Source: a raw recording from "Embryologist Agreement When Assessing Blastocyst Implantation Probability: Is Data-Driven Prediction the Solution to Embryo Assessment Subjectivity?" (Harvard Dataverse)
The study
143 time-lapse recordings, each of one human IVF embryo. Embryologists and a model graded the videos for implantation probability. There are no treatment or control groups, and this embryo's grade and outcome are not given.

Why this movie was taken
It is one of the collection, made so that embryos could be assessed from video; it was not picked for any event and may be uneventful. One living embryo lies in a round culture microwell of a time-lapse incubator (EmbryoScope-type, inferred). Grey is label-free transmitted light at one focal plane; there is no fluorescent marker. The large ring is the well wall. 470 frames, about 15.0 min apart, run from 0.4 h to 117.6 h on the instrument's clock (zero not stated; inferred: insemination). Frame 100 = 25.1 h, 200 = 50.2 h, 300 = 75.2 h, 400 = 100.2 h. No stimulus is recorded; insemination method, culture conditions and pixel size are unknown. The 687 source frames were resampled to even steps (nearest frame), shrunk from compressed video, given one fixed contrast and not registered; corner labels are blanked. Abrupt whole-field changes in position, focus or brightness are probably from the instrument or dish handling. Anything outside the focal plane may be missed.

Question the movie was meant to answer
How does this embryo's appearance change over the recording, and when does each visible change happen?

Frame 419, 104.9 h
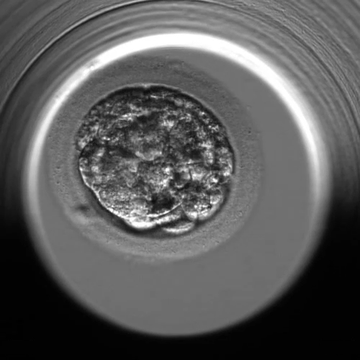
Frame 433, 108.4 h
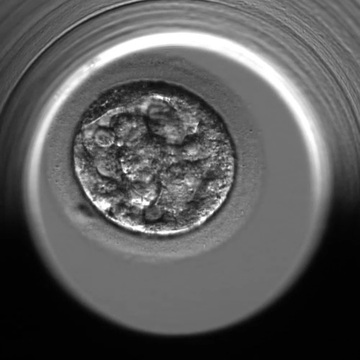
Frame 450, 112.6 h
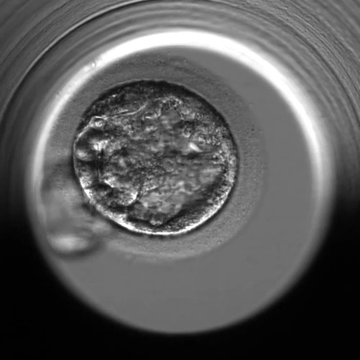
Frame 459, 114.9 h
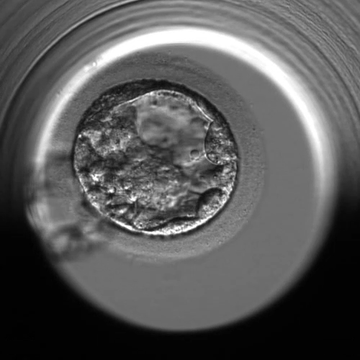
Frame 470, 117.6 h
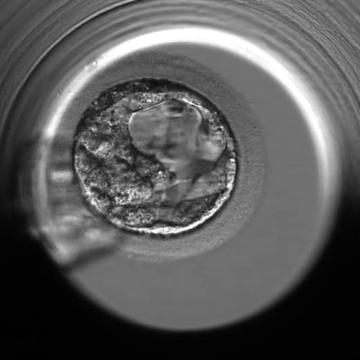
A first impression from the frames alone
The external outgrowth and the internal fluid pocket vanish together in one collapse, suggesting a shared fluid pressure. Seen: a vesicle swells outside the zona from 108.9 h. Between 110.1 and 110.4 h the embryo shrinks, its pocket closes and the vesicle disappears. The embryo refills by 111.1 h and the outgrowth returns at the same spot from about 112 h, larger. Established: blastocysts can collapse and re-expand as the trophectoderm leaks and reseals. Inference: the vesicle is a hernia of the cavitating epithelium or a sac connected to it, so it works as a pressure gauge from the start of cavitation. Here it begins when only a small pocket is visible and the zona is unthinned.

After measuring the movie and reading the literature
Blister through zona opening collapses with the embryo
A bulge outside an embryo's shell vanished in the same 15-minute step in which the embryo shrank, then returned larger as it refilled (one event); in a second embryo, whose shell had a visible cut, the bulge and the embryo shrank together at four of four abrupt collapses.

The event is real, and in the main movie it is a single event. A vesicle emerges at a dark spot in the zona at 108.65 h, swells until 110.15 h, and is gone one frame later, when the embryo's projected area falls 6.7% and its small fluid pocket closes. Zona, spot and background hold still, and a control sector shows nothing. The embryo regains its area at about 112 h, later than the first reader wrote, and the vesicle returns at the same spot as it does so, then grows larger.

The first reader thought it notable that this began with an unthinned zona. The likely reason is that the zona was already open. The spot is seen at this place from the handling jump at 69.1-69.4 h. A second embryo, PBWF_1082, is clearer because its opening lies in focus: two clean cut lines across the zona appear around a jump at about 70.5 h. This looks like day-3 laser-assisted hatching, although the record mentions none. At about 108 h an epithelium-lined sac comes out there.

That sac deflates abruptly four times, and at four of four the body shrinks in the same sampled step. With the main movie this makes five of five abrupt collapses in two of four embryos. It supports connected fluid but does not prove it: body and sac were cut from one mask, and smaller changes disagree. In the main movie a later 3.8% dip in area came with a larger vesicle, and in PBWF_1082 the sac once shrank 21% as the body grew. I therefore reject a continuous pressure gauge. The sac lost 59-73% while the body lost 2.5-8% and kept an open cavity, so the sac may itself leak, or contract. At 15 min and one focal plane neither order nor cause can be settled. The other two embryos showed no collapse in the frames sampled and are no test.

The origin of the main embryo's opening is also open. It grew a round vesicle on its zona at about 10.6-12.7 h, which could mark an older hole such as an injection track. Matching zona texture across the day-3 jump failed, although the method worked on controls.

The biology is known. Day-3 or day-4 opening is used to make trophectoderm herniate by day 5, and collapse is common in human blastocysts. A mouse study described collapse of the portion outside the zona, noted it in human recordings, and proposed water flow from inside to outside. What remains is an early, clear human example of modest interest.

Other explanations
1. An older opening, e.g. an ICSI puncture (insemination method unknown). For: a round vesicle grows on the zona at f42-50 (about 10.6-12.7 h) and persists, changing shape, to 69 h. Against: no sharp channel seen then. Texture matching across the 69 h jump failed (best 0.16; controls 0.74-0.98), so old and new spots are neither linked nor separated. About 0.35.
2. A separate bleb or fragment lysing by coincidence. For: out of focus; VVEG_1267 shows a persistent round bleb. Against: same-step fall, return at the same spot with refilling. About 0.08.
3. Focus, rotation or handling artefact. Against: zona, spot and background stable through f440-441. About 0.02.
4. Active contraction pulling it in, rather than leakage. Looks the same at 15 min; compatible with herniation. About 0.25.
5. Hernia bursts first and drains the body, or the body leaks first. Unresolved.

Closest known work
PMC5383253 (opened): nearest. In mouse '8'-shaped hatching the portion outside the zona collapses as the inside does; outside collapse was more common than inside; the authors say earlier human recordings show it, and propose that water flows from inside to outside and that the outside expands readily without zona resistance. Same: an external portion that swells and collapses, connected fluid proposed. Differs: mouse, later hatching stage. Left as new: only a human example at the onset of cavitation, with same-step falls counted at 5 of 5 abrupt collapses in 2 embryos.
PMC13025827 (opened): a hole made on day 3 or 4 lets trophectoderm herniate on day 5-6. Differs: no collapse dynamics in the passages read.
PMC3606362 (opened): in mouse, small laser openings give early hatching.
PMC10546075 (opened): spontaneous collapse pooled at 37% of human blastocysts; two included studies used day-3 or day-4 assisted hatching; it cites Esbert 2017 on assisted hatching and collapse frequency (not opened).
PMC6993169 (opened): collapse by time-lapse; nothing on hernia in the passages read.

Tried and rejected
Matching zona texture across the 69 h jump, to test whether the day-5 opening is the site of the 10.6 h vesicle: controls worked (0.74-0.98), the real comparison did not (0.16), so no claim. Pocket area by local smoothness: too noisy for timing. Hernia/body split in PBWF_1082 fails at f463-464 and f467, where the hernia is counted as body, and f466 repeats f465. A claim that vesicle size tracks embryo area continuously: dropped, because of f451-461 in the main movie and f468-469 in PBWF_1082.

